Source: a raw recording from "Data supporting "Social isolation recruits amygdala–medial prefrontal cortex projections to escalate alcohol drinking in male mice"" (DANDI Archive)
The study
The authors image neurons of the basolateral amygdala (BLA) or medial prefrontal cortex in male mice before or during social isolation, in a cued two-bottle drinking task and a resident-intruder task. They ask how isolation and the BLA-prefrontal pathway affect alcohol drinking and neural responses to alcohol and social contact.

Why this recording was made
It is one of many, not chosen for what it shows, and may be uneventful. It is trial 1 of 30 of a 10% sucrose versus water session, before isolation, in freely moving mouse Cohort13b-M2-2, without optogenetic stimulation. Prelimbic cortex is seen by one-photon miniscope through a GRIN lens; GCaMP7f brightens when a neuron is active. Left: background-filtered fluorescence. Right: each pixel minus its 25th percentile in this clip, a difference and not dF/F; contrast is fixed. Clip 0 to 59.7 s, 200 frames, about 0.3 s apart, each averaging 3 raw frames, so fast changes are blurred. No motion or bleaching correction by the clip makers; scale not recorded; the view may be rotated or mirrored. Cue light at 9.8 s signals about a minute of access to both bottles. Sucrose licks: 193 from 18.9 to 44.3 s, 81 from 46.7 to 59.6 s; no water licks.

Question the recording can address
Does prelimbic activity change around the cue or sucrose licking, and if so where and when?

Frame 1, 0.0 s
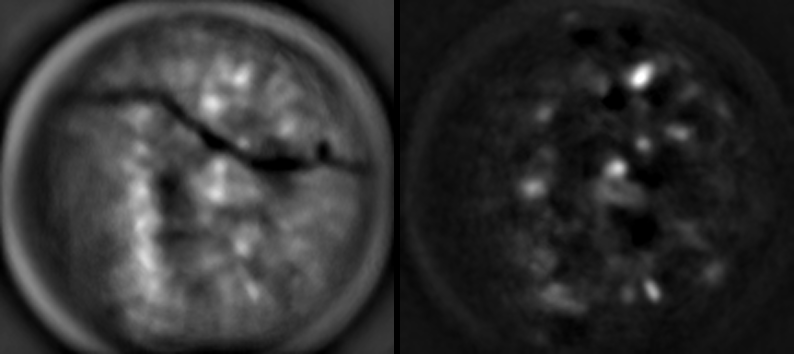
The prelimbic cortex helps link cues and rewards to action. Its excitatory pyramidal cells, restrained by local interneurons, exchange signals with the amygdala, thalamus and striatum. When a neuron fires, calcium enters through voltage-gated channels and binds GCaMP7f, which brightens quickly and fades over roughly a second or less after brief firing, longer after bursts. The lens collects light from many depths, so compact spots are probably cell bodies, while broader haze mixes neuropil and out-of-focus cells. A blood vessel crosses the tissue as a dark branching line, because haemoglobin absorbs the light, and makes a useful landmark.

The mouse is almost 10 s from the cue and 19 s from its first sucrose lick, yet the network is already active. About ten compact sources stand above their own low baseline, on both sides of the vessel; the strongest lies well away from it, and another sits close beside it. Most of the field stays near baseline, so activity is sparse and spatially scattered, presumably reflecting spontaneous firing or ongoing behaviour. Several patches lie below baseline, perhaps cells that will be more active later, though motion or background filtering could also produce them. This pre-cue pattern is the reference for asking whether cue or licking recruits, suppresses or leaves unchanged particular neurons.

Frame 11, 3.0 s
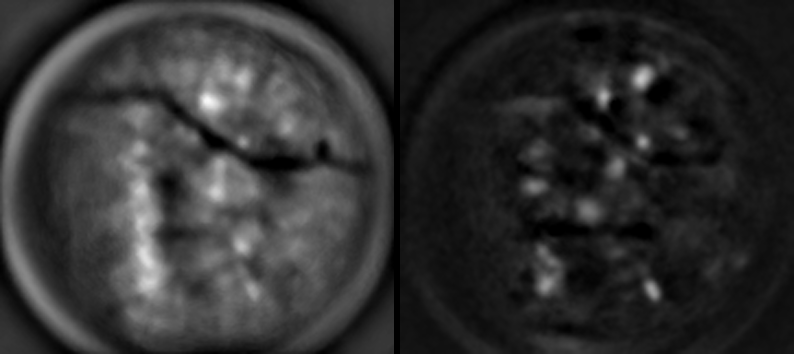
Before any cue, prelimbic activity passes from one small set of neurons to another instead of rising or falling together. The cell close beside the vessel stays bright until about 0.9 s, then fades through 3.0 s, and the strongest cell away from the vessel also dims. This slow loss suggests that their firing has eased while calcium is cleared and GCaMP7f releases it, perhaps with a few further spikes. Meanwhile, a rounded source deeper in the field on the near side emerges by 1.5 s and persists, a small cell across the vessel brightens and then partly fades, and a clustered patch along the tissue margin stays active from 0.6 s. One elongated source barely changes, fitting sustained firing or a slow background offset.

Such staggered turnover probably reflects ongoing behaviour or internal state. The vessel outline comes and goes within fractions of a second, so slight brain movement probably explains it and some of the dark patches, which cannot be read as inhibition.

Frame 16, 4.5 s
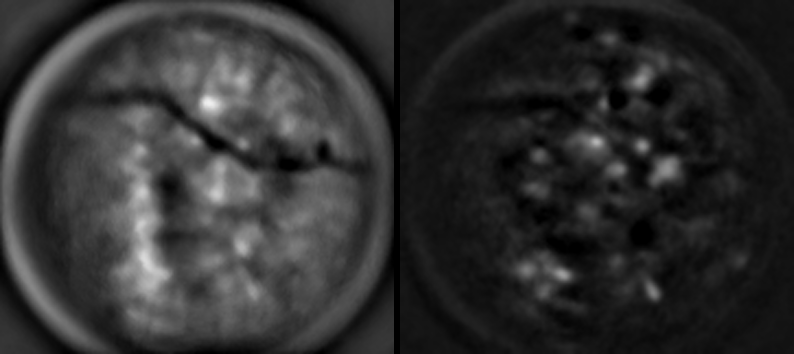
Prelimbic activity keeps moving between small sets of neurons, still about 5 s before the cue. Two sources just on the near side of the vessel come up almost together: both are barely visible at 3.6 s, clear by 3.9 s and brighter by 4.5 s. A rise over about a second suggests a run of spikes loading calcium faster than the cell clears it, perhaps driven by shared input, although two coincident onsets could be chance. One has a compact core inside a haze, as expected of a cell body with neuropil or deeper cells around it. The other is broad and overlaps the vessel edge, which also thins there, so reduced shadowing may contribute.

Meanwhile the rounded deeper source fades steadily, and the marginal cluster redistributes into separate spots, probably different neighbouring cells. A round, cell-sized patch below baseline outlasts the dark band around it and overlies a visible bright cell, so that neuron may be relatively quiet, though a small tissue shift remains possible.

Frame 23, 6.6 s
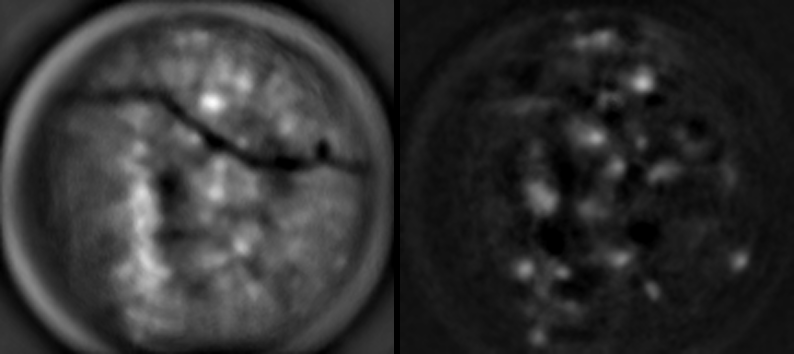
The prelimbic network hands activity on again, still before the cue, so these onsets need neither cue nor sucrose. Beside the marginal cluster, a broad source barely visible at 5.4 s brightens sharply by 6.0 s and peaks near 6.3 s, as expected if one or more neurons fire a burst. It lies on the bright tissue ridge, however, and a dark patch deepens beside it, so a small shift could add to the change. A compact source near the opposite edge of the field builds from about 5.1 s without such a dark partner, making it a more convincing active cell. Another emerges by 6.0 s, and a cell across the vessel also strengthens.

The two sources that rose together now part: the compact core stays bright, while the broad one shrinks and fades. This weakens the idea of sustained shared drive. The broad source changes shape between 4.8 and 5.1 s, as the vessel's dark trace disappears, so movement probably contributed to its signal. The round patch below baseline persists through this shift, fitting a quieter neuron better than brief motion.

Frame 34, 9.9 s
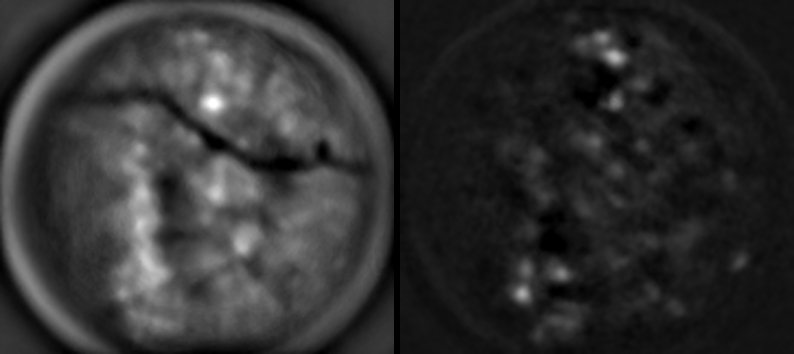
By the time the cue light comes on, prelimbic activity has contracted to a few neurons, and the changes leading there began earlier. Across the vessel, the cell with the brightest resting fluorescence rises from 6.6 to 7.8 s, stays bright through 8.7 s, then weakens, as expected from a burst followed by calcium clearance. Its neighbour fades as it rises, but simple turnover explains this without inhibition between them. A cell farther from the vessel emerges by 9.3 s and is stronger at 9.9 s, while a spot in the marginal cluster strengthens from 8.4 s. Both onsets precede the cue at 9.8 s, and 9.9 s is too early to judge a GCaMP response to it.

The ridge source and compact core near the vessel fade over seconds, while the edge cell persists longer before dimming. The round patch below baseline disappears by 7.8 s, along with vessel-edge signal. Movement may therefore have contributed to it, weakening my earlier quiet-neuron reading, although renewed firing remains possible. The vessel-wide flash at 9.3 s is movement, not recruitment.

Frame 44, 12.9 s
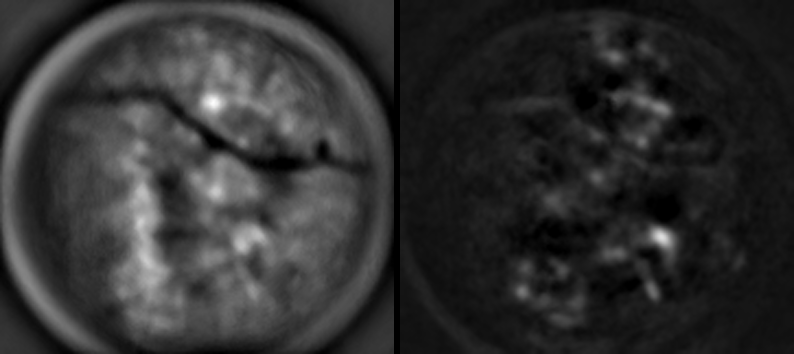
Within three seconds of the cue, prelimbic activity shifts to other neurons without a field-wide surge. Across the vessel, a source appears by 10.5 s; then a compact cell against the vessel is clear by 11.4 s and stays bright through 12.3 s, joined by an arc of signal that may mix several cells and neuropil. On the near side, a source at one flank of the rounded cell that earlier carried the dark patch emerges at 12.0 s and brightens strongly by 12.9 s, as expected if successive spikes load calcium faster than it clears. The marginal cluster and the cell far from the vessel fade.

These onsets follow the cue and precede licking by at least 6 s, so they cannot report sucrose taste. They could reflect the cue, orienting or approach, but one trial cannot separate these from the turnover seen earlier. The vessel darkens at 10.8 s and partly reverses by 12.9 s, so movement contributes. A thin streak that sharpens over these seconds overlies the elongated source seen at the start, which had dimmed before the cue. That favours an elongated cell or neuronal process over a vessel edge, though movement may sharpen it.

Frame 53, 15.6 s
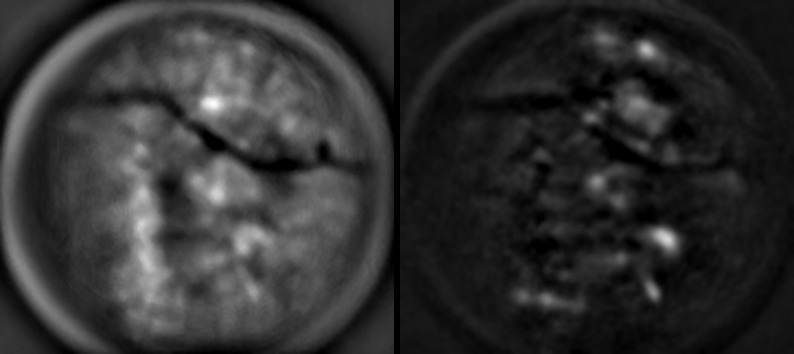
About three to six seconds after the cue and still before the first lick, several prelimbic neurons hold or build activity instead of quickly handing it on. The source on the flank of the rounded near-side cell stays bright throughout, outlasting the decay expected after a brief burst, so it is probably still firing. A different near-side cell, lying between that source and the vessel and faint since about 11 s, strengthens gradually. Across the vessel, a cell near the field edge rises from 13.2 s and is strong by 15.6 s. The arc fills into a broad patch by 14.7 s, probably as cells or neuropil within it become active, while the cell against the vessel fades.

The vessel's dark trace comes and goes repeatedly, but these trends continue through it, so movement alone is a poor explanation. The short streak beside the brightest source also persists, favouring a neuronal process or elongated cell over a vessel edge. Sustained approach or reward expectation could drive this activity, but behaviour is not visible here, and one trial cannot establish cue dependence.

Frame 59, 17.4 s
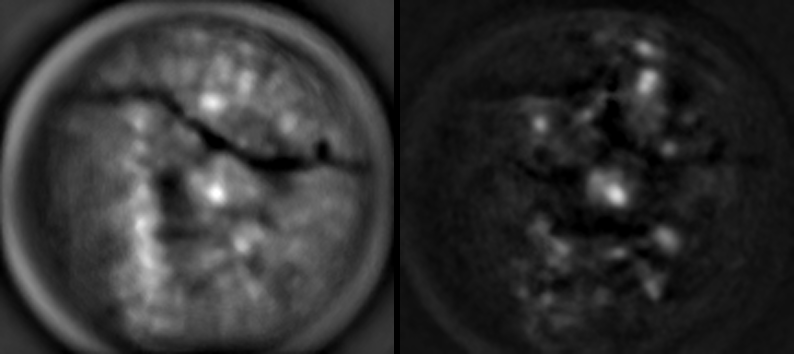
In the last few seconds before the first lick, prelimbic activity passes to new neurons, so the hold I described was temporary. The gradually strengthening near-side cell now proves to be one of at least two adjoining sources. The one farther from the vessel climbs from 16.2 s, overtakes its neighbour by 16.8 s and is among the strongest by 17.4 s, as expected if repeated spikes keep adding calcium. Meanwhile, the source on the flank of the rounded cell declines gradually, probably because its firing is easing.

Across the vessel, the broad patch fades while a compact cell at its far edge appears by 17.1 s and brightens quickly. A small cell on the near side emerges from 16.8 s. These rises begin before the tissue shift at 17.4 s, which probably explains the new dark bands and the blurred streak, and makes the new spots along the margin uncertain. The neurons could be tracking approach to the spout, but not sucrose taste.

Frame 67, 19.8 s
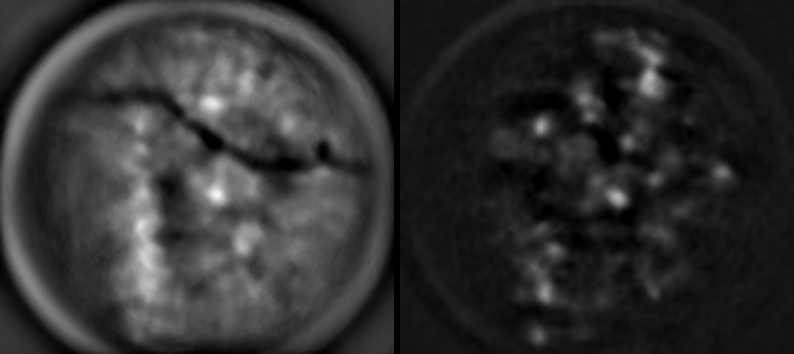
As sucrose licking begins at 18.9 s, prelimbic activity is mostly carried over from the approach, with no immediate field-wide surge. The stronger cell of the near-side pair peaks around 17.7 s and then declines slowly, its neighbour fading further, so firing probably eased before sucrose contact. The small near-side cell climbs to a peak by 18.3–18.6 s and weakens after licking starts. Because both declines begin at or before the first lick, taste-driven inhibition is a poor explanation.

Across the vessel, the broad patch recedes while the compact cell at its far edge stays bright, suggesting its firing continues. A spot at the far end of the tissue ridge appears by 18.3 s, and another farther up strengthens by 18.9 s, too early for a sucrose response.

A source close to the vessel's short side branch emerges by 19.5 s and strengthens at 19.8 s, making it a candidate for lick-related activity. New dark bands at 19.8 s suggest movement, however, so its rise and other new spots beside the vessel remain tentative.

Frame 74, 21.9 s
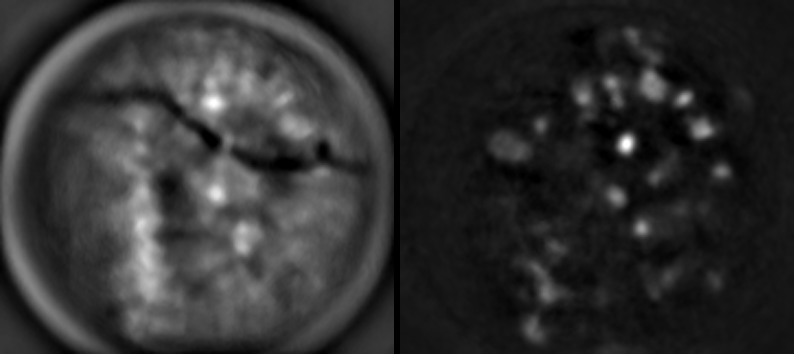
Within about one to three seconds of the first sucrose lick, a new set of prelimbic neurons becomes active, giving the best candidates so far for lick-related recruitment. A cell overlying or abutting the vessel, barely visible at 19.8 s, brightens steeply by 20.4 s and stays intense to 21.9 s. Its emission interrupts the vessel's shadow while the rest of the vessel stays put, so a strong, sustained spike train explains it better than movement.

A near-side neuron, in the part of the rounded cell nearest the vessel, follows from 20.4 s. Across the vessel, two sources emerge around 21.0 s and strengthen, joined by another pair by 21.6 s. The source by the vessel's side branch persists as the dark bands fade, strengthening its reading as a real active cell.

Meanwhile, the strong approach-period cell keeps declining, so activity is redistributed rather than uniformly raised. Staggered onsets could reflect taste, licking movements or reward evaluation; one trial cannot separate these from ongoing turnover.

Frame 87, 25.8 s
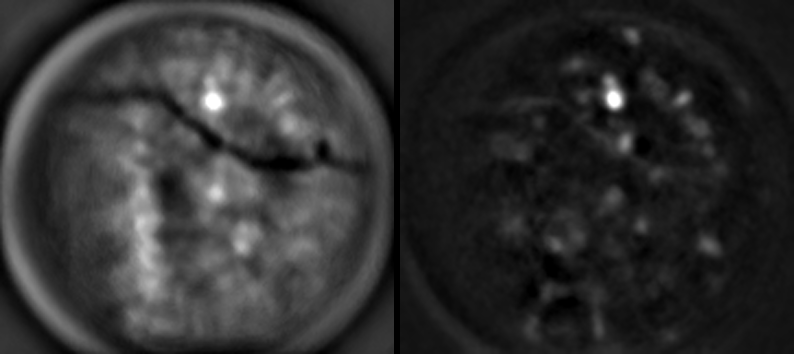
Sucrose licking continues, but much of the prelimbic activity that emerged near its start wanes, while one site across the vessel takes over. There the cell with the brightest resting fluorescence climbs steeply from 21.9 to 23.1 s and stays intense through 25.8 s, probably because repeated spikes keep replenishing its calcium. A dimmer adjoining source leads it by roughly half a second, peaks near 22.5–23 s and then fades while the stronger cell stays bright, so it is probably a second cell. Because the stronger cell was also active before the cue, its firing is not specific to sucrose.

The vessel-side cell declines over about 4 s, slower than expected after one brief burst, so its firing probably tapers. Two other cells across the vessel peak near 22.5 s and then fade. This suggests that recruitment around lick onset is largely transient, rather than following licking throughout.

A broad, faint patch beside the tissue ridge appears by 24.0 s, perhaps out-of-focus cells or neuropil, and a near-side cell emerges by 25.2 s. Vessel-edge traces at 25.8 s indicate movement, leaving the new marginal bands uncertain.

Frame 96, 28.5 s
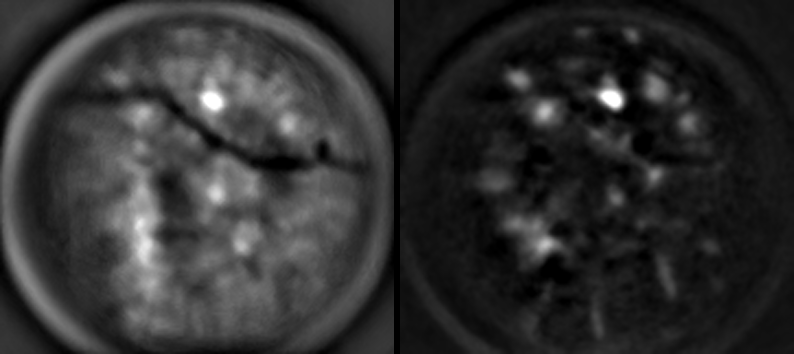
Mid-bout, the prelimbic network adds new active neurons in a staggered sequence while one cell remains strongly active. The brightest cell across the vessel stays intense throughout, probably because continued spiking offsets calcium clearance. Its dimmer neighbour keeps fading through 28.5 s, which supports two separate sources.

A cell beside the tissue ridge, faint at 25.8 s, jumps by 26.4 s and then dims, like a short burst. Toward the vessel's end farthest from its side branch, a near-side cell builds from 27.0 s to a strong, compact signal by 27.6 s and holds it. Two cells across the vessel follow by 28.2 s, while the near-side cell noted at 25.2 s fades. This spread of onsets during ongoing licking argues against a simple common response to every lick, though posture, licking rhythm or reward evaluation could still contribute.

Dark patches grow from 27.0 s, so movement probably adds to the broad ridge signal. A thin streak deep in the near side is already clear by 26.1 s, before those patches, and fades gradually, so it may be a neuronal process or an elongated out-of-focus cell.

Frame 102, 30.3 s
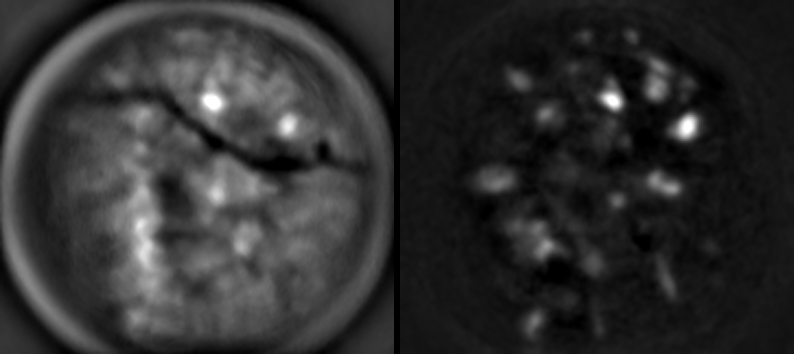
The prelimbic network continues its turnover mid-bout, with one neuron across the vessel, near the field edge, now joining the dominant cell. This neuron, one of the pair that appeared by 28.2 s, climbs steadily from 28.8 s and is among the brightest by 30.3 s. A rise over more than a second fits repeated spikes adding calcium faster than it is cleared. The dominant cell stays intense but shrinks slightly, so its firing may be starting to ease.

The near-side cell toward the vessel's end farthest from its side branch fades gradually, making its activity a burst of a few seconds rather than a response lasting the whole bout. Farther out on that side, a broad source strengthens by 29.1 s and holds. Nearer the side branch, just beside the vessel, a second compact source emerges from about 29.4 s and matches its neighbour by 30.3 s, probably two adjoining cells active in sequence.

These gains continue after the vessel-edge trace fades around 29.4 s, so movement explains them poorly. The deeper thin streak wanes steadily through and after that trace, so it does not simply follow the movement. A ridge source that peaks near 29.1 s, during the shift, is less certain. Different neurons rise and fall while licking continues, so lick timing alone does not explain the pattern.

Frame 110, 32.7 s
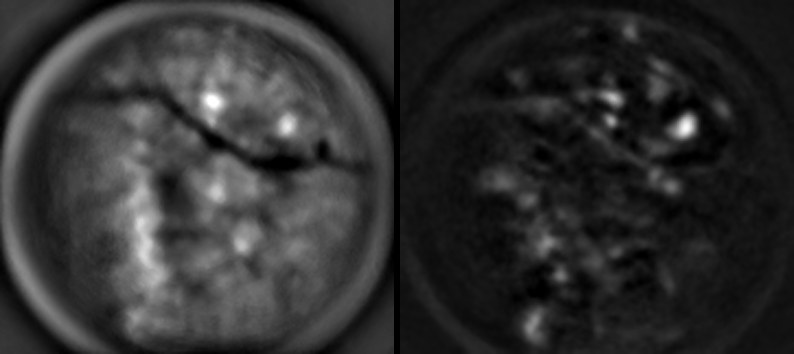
Mid-bout, prelimbic activity eases at several sites and the lead passes between two neurons across the vessel. The long-dominant cell dims steadily from 30.3 to 31.8 s, well before the vessel-edge trace returns, so its firing has probably slackened while calcium is cleared. The neuron near the field edge stays intense and is now clearly the stronger, probably because continued spiking replenishes its calcium. Two cells farther along that side fade, and so does the adjoining near-side pair just beside the vessel, after its second member peaks near 30.9 s. The pair then weakens almost in parallel, which fits shared loss of drive but could equally be two bursts ending by chance.

Beside the tissue ridge, a compact source emerges by 31.2 s and persists, making it a plausible newly active cell. Another replaces a dark patch by 32.4 s, and a spot appears between the formerly dominant cell and the vessel. Both are tentative, because vessel-edge lines at 32.4–32.7 s show tissue movement. Because licking continues through this decline, prelimbic activity here does not simply follow sucrose intake.

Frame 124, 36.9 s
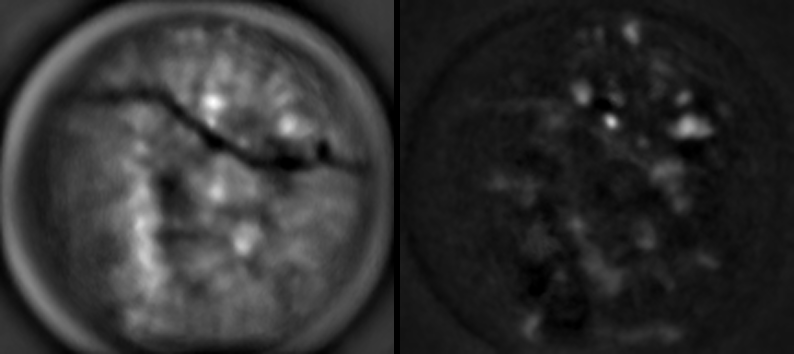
Mid-bout, prelimbic activity shifts to a cluster of neurons across the vessel while the tissue ridge quiets. The spot between the formerly dominant cell and the vessel, which I called tentative, strengthens to 34.2–34.8 s and stays bright even when the vessel-edge trace fades, so it is probably a real cell in sustained firing. A neighbour emerges at 33.3 s and persists, whereas a small cell nearer the vessel appears at the same time and fades over about 3 s, as after a short burst. The formerly dominant cell keeps dimming.

The field-edge neuron declines gradually to 35.4 s. A small cell near it appears by 34.8 s, and by 36.3 s the field-edge neuron's own signal widens sideways as a second, adjoining cell joins. Both newcomers occupy sites that peaked near 22.5 s, so neurons can re-engage within one bout. On the near side, the rounded cell becomes weakly active by 35.4 s, and a broad patch forms against the vessel by 36.9 s.

Ridge sources fade as dark patches deepen, so movement may contribute there. Turnover during continued licking again suggests no fixed sucrose ensemble in this trial.

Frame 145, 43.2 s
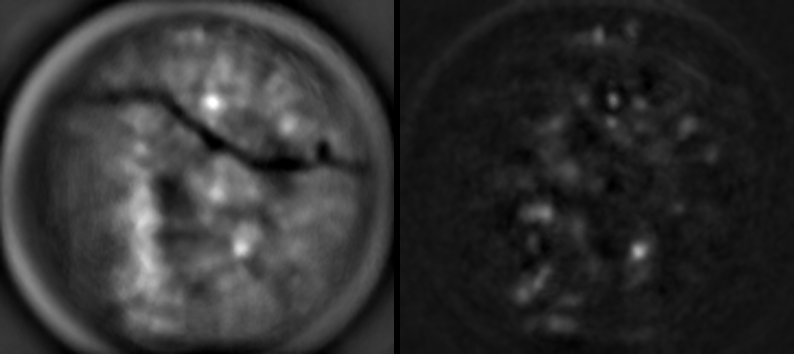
Late in the first sucrose bout, prelimbic activity leaves the cluster across the vessel and passes to the near side, while the network as a whole quiets: the strongly bright share of the tissue falls to its lowest level so far, although licking continues. The sustained spot between the formerly dominant cell and the vessel and the field-edge neuron both dim over several seconds, as expected if firing tapers while calcium is cleared. The formerly dominant cell rises from near baseline after 39 s, peaks weakly near 40.5–40.8 s and fades, so it can re-engage within one bout.

On the tissue ridge, a compact cell is strong by 39.0 s and declines through 41.1 s. By 42.0 s its signal has widened sideways, probably because an adjoining cell joins. A marginal cell stretches into a streak by 41.1 s, either from a neighbour or process, or from tissue shift.

By 43.2 s a compact source flares about 1 s before licking pauses. It lies at the deeper pole of the rounded near-side cell, about one cell's width from the part active after 20 s, so it is probably a separate neighbour. It could relate to bout ending, but turnover alone could explain it.

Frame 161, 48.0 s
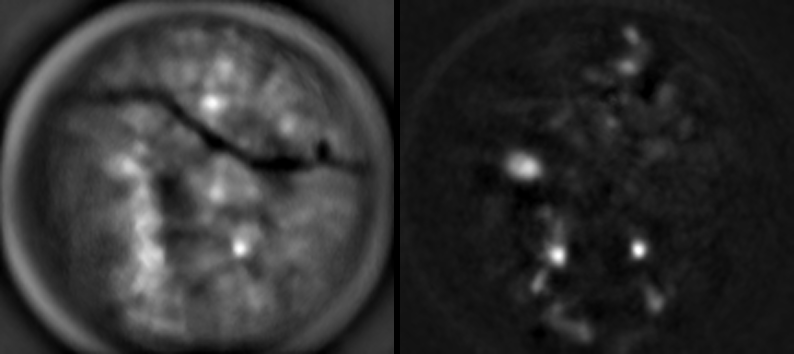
Prelimbic activity bridges the pause between sucrose bouts, then spreads to a new pair of sites as licking resumes at 46.7 s. The compact source at the deeper pole of the rounded near-side cell is intense by 44.1 s, just before the pause, and stays bright through 48.0 s, shrinking slightly. Seconds of bright signal suggest continued spiking, and its persistence into the next bout weakens my suggestion that the flare relates to bout ending.

Across the vessel, a cell near the field edge builds from 45.6 s and is clear by 46.5 s, before licking resumes, so it could track re-approach but not renewed taste. A broad source beside the tissue ridge, faint at 46.5 s, emerges by 47.1 s and is intense by 48.0 s, along with a compact ridge cell. Both keep rising as the vessel-edge trace of 47.1 s fades, favouring firing over movement. The broad one may be out of focus or several cells.

No vessel-side cell lights up strongly as at the first bout's start, so the two onsets recruit largely different neurons here. The compact ridge site was only weakly bright around the first lick, and already before it.

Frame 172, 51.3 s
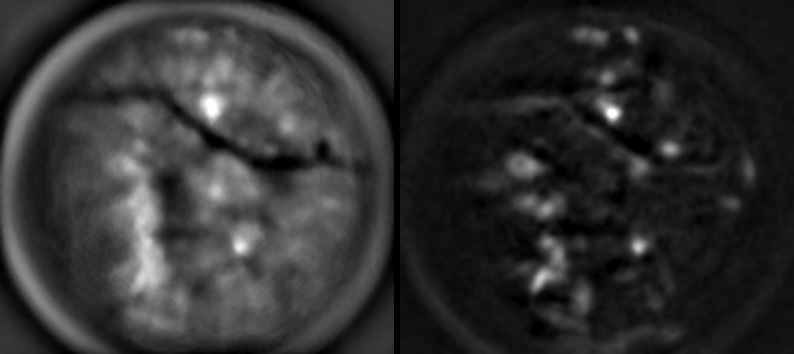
About 2.5 s into the second bout, a neuron across the vessel that lies beside the first bout's dominant cell takes the lead. This cell emerges at 49.2 s, climbs steeply by 50.1 s and is near its maximum by 50.4–50.7 s, before the strong vessel-edge trace of 51.3 s, so repeated spiking explains it better than movement. It is centred about one cell's width nearer the vessel than the first-bout cell, at or beside the spot that fired around 34 s, and tissue shift is far too small to account for that distance. The first-bout cell itself stays near baseline. Strong activity a few seconds into each bout thus comes from neighbouring neurons, not from one repeating cell.

The broad source beside the ridge peaks around 48.6 s and fades over seconds, and the compact near-side source dims slowly, probably as firing tapers. The compact ridge cell gains an adjoining source by 48.6 s, while an elongated source nearby strengthens to 49.2 s, suggesting local recruitment. Two sources flanking the vessel appear by 50.1 s; the one across it keeps strengthening. Patches between the broad source and ridge appear by 50.7–51.0 s and are clearest during the 51.3 s shift, so they remain tentative.

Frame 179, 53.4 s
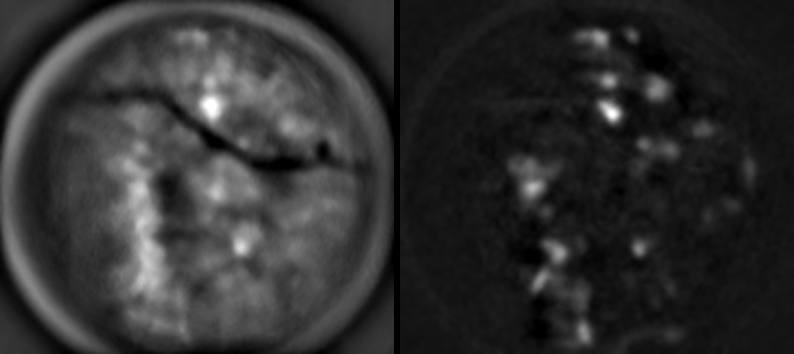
The leading cell across the vessel keeps firing as the second bout continues, while prelimbic activity around it broadens. This cell stays intense after the vessel-edge trace clears by 51.9 s, which supports continued spiking, while the adjoining first-bout cell remains near baseline. Farther from the vessel, a rounded source builds steadily from 51.9 to 53.1 s and holds. Its growth fits repeated spikes adding calcium, although a dark patch deepening beside it means a local shift could contribute.

Of the two sources flanking the vessel, the near-side one fades. The one across it dims slowly while a smaller neighbour appears at 52.2 s and nearly matches it by 53.4 s, probably a second cell. The compact near-side source also weakens.

The tentative patches between the broad source and ridge fade by 52.8 s, so movement probably boosted them. Between them and the waning broad source, a new source appears at 53.1 s and sharpens by 53.4 s, perhaps a cell starting a burst.

